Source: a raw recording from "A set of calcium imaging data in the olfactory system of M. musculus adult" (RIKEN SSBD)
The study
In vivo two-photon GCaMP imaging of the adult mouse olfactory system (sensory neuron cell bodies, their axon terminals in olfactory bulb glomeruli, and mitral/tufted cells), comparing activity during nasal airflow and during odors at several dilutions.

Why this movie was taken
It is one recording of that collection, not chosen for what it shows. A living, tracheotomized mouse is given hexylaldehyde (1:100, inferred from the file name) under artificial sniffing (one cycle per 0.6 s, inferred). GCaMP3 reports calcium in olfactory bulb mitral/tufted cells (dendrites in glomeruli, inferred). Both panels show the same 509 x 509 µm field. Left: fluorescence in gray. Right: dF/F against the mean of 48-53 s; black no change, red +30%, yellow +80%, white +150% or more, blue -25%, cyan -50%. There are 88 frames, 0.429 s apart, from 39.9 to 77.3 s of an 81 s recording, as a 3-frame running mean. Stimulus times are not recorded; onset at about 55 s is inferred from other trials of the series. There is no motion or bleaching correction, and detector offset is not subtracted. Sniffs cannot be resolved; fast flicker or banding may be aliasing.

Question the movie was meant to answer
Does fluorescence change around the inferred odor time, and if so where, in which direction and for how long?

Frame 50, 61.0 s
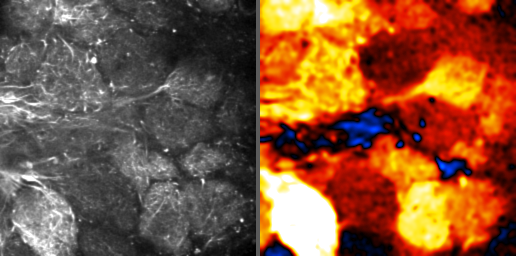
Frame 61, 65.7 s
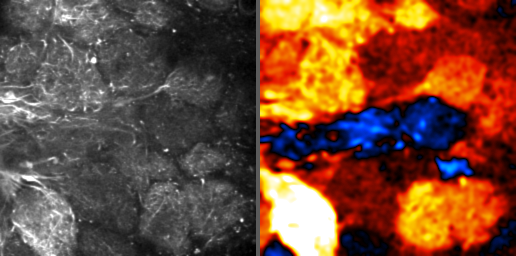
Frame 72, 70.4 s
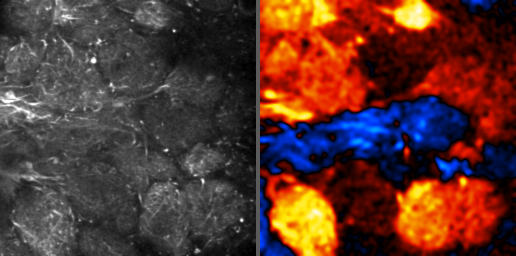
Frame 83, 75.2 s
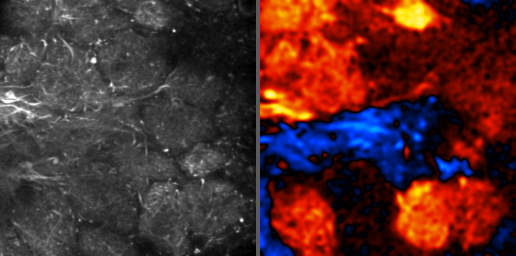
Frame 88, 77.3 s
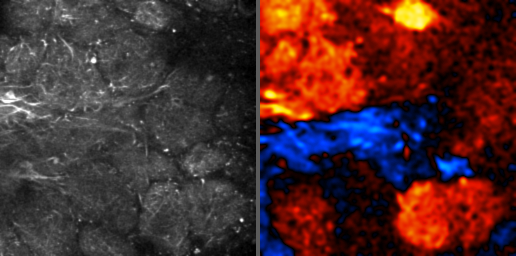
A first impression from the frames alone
Tonically bright dendrite-like strands are suppressed by odor and stay suppressed, losing their sniff-period swings. Seen: small islands below reference appear among the strands at 58.0 s, while most of the field is strongly excited. They merge, deepen to about -29% and are unchanged at 77.3 s, long after the probable odor offset. The deficit is streaked along individual strands, which fade from the fluorescence panel. Per the notes, the same zone carried the 1.5 s aliased sniff swings before odor and loses them afterwards. Established: GCaMP3 reports decreases only when resting calcium is well above its floor. Inference: these processes fired with airflow before odor and were silenced for at least 10 s after it. A drop this large and lasting is not explained by the background. Stimulus-locked movement or blood-volume change is not excluded.

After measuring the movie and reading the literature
Odor dims airflow-driven olfactory bulb dendrites for seconds
In one mouse olfactory bulb field, most of a group of dendrite-like strands that pulsed with clean-air sniffs dimmed a few seconds after a strong odor began, pulsed far less, and had not recovered about ten seconds after the odor probably ended, in both trials examined.

The decisive controls are missing: no structural marker, focal stack, breathing trace, airflow-only trial or block of inhibition. The claim therefore concerns one field, one odor and two trials.

Clean air already drives some output dendrites. A bundle of strands at centre-left swings by about 3% of baseline at 0.66 Hz, where a 0.6 s sniff should alias. I divided the bundle into 24 pieces using only baseline brightness. In both trials 21 of 24 carry the swing.

Hexylaldehyde starts near 55 s. All 24 pieces first brighten, partly perhaps through light from neighbours. Later, 16 of 24 end more than 10% below baseline in both trials, while 2-3 end above. Of the 21 rhythmic pieces, 19 lose over half their swing. The strand core ends 27-28% down and its swing falls by 83-91%, though a small rhythm remains above control. Glomeruli elsewhere still pulse, so air was flowing; but the right glomerulus also loses measurable rhythm without being suppressed. Odor probably ended near 67-68 s (inference), so the deficit lasts about 10 s more. Recovery lies outside the excerpt.

The late map repeats across trials (r 0.976), the trials are not duplicates and lateral motion is at most 0.2 px. A sham comparison before odor finds at most 0.16% of the field below -10%, against 14-15% late. Three-frame averaging weakens and aliases the sniff signal and blurs timing, but cannot produce a lasting strand-specific fall. A focus shift is unlikely because faded and kept strands intermingle, yet it is not excluded.

The strands do not behave as a unit. Contrast fades below 0.6 in 12 of 24 pieces and stays above 0.9 in 7-8. The steep fall from 57.1 s applies to pixels selected for fading.

Does resting airflow drive mark what odor will suppress? Pixel correlation suggested so (-0.5), but it is mostly one region: outside it the correlation is -0.2 to -0.3, and only 2 of 6 sniff-modulated regions are suppressed. I reject the general rule.

The decrease is seen; silenced spiking and its cause are not. Adaptation of excitatory drive and inhibition by neighbours fit about equally. The nearest paper opened, PMC8059884, reports dendritic suppression usually with reduced glutamate. What may remain new is the joint, lasting fall of mean and airflow rhythm. The source paper was not readable and may plot these trials.

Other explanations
1) Axial movement/focus (about 7%). For: no z-stack; strand tile correlation falls to 0.71. Against: other structures keep 0.86-0.94, shift at most 0.2 px, kept and faded strands intermingle, rhythm changes too.
2) Blood volume/absorption (about 3%). For: slow persistent dip. Against: it is strand-specific, and uniform dimming of 27% cannot remove 83-91% of the swing. Dark gaps rise 46-49% late, but this includes neighbour light and is weak evidence.
3) Bleaching or damage (<2%). Against: flat before odor; trial 9 starts as bright, with trial order inferred from file number.
4) Airflow stopped or weakened (about 3%). For: the right glomerulus also loses measurable rhythm. Against: central, lower-left and upper-right glomeruli keep it.
5) Adaptation of sensory or external tufted drive. For: excitation precedes suppression and sniff input is lost; suppression usually accompanies reduced glutamate in PMC8059884. Against: part of the early rise may be neighbour light; no input imaging here.
6) Lateral inhibition. For: excited neighbours, some still +60% at 75-78 s. Against: nothing decisive in this movie.
7) Spontaneous down-state (<2%). Against: same time in both trials.

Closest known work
Nearest opened: PMC8059884 (passages). Same: odor suppresses ongoing activity in mitral/tufted dendrites, usually with reduced glutamate. Different: passages seen do not report loss of airflow rhythm lasting about 10 s after odor.
PMC13116878 (passages): uneven, partly airflow-driven basal glomerular activity said to permit odor-evoked decreases; predicts this result but does not show it in passages read.
PMC8474650 (passages): output glomeruli suppressed in 9 of 500 measurements; no sniff-rhythm analysis seen.
PMC6597857 (passages): detection of suppression depends on baseline activity; 9.5% of superficial tufted cells and no mitral cells respond to clean air.
PMC4585128 (passages): 30 s odor lowers later odor responses for minutes, attributed to the periphery; airflow activity not tested in the passages read.
PMC3578271 (passages): odor-inhibited juxtaglomerular cells. PMC11908152 (passages): suppressed and non-monotonic output glomeruli.
Not readable: Economo 2016 PMC6474342, Patterson 2013 PMC3761593; both may contain lasting suppression.
Left as possibly new: only the joint fall of mean and airflow rhythm in the same strands, persisting after odor.

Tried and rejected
General rule 'sniff-modulated tissue is suppressed': pixel rho -0.50/-0.54 and shift-null p about 0.0005, but outside the largest suppressed region rho is only -0.22/-0.28, and by region 2 of 6 are suppressed, 2 flat, 2 excited. Rejected as a rule. The slow raw decline as the strands' own time course: doubtful, because faded-strand contrast drops by 57.1 s, but this subset was selected for fading; all strand pixels fall only to 0.6. Lateral motion, saturation, bleaching, duplicate trials: not causes. Projection and averaging: each file is one scanned plane according to the record, smoothed by a 3-frame mean; this attenuates and aliases sniffs and can blur timing by about 0.4 s, but cannot make a 10-20 s decrease or a strand-specific one. The excerpt ends at 77.3 s, so recovery is unseen. An approximately 140 degree sniff-phase difference between suppressed and excited areas depends on assumed row timing and was not pursued.

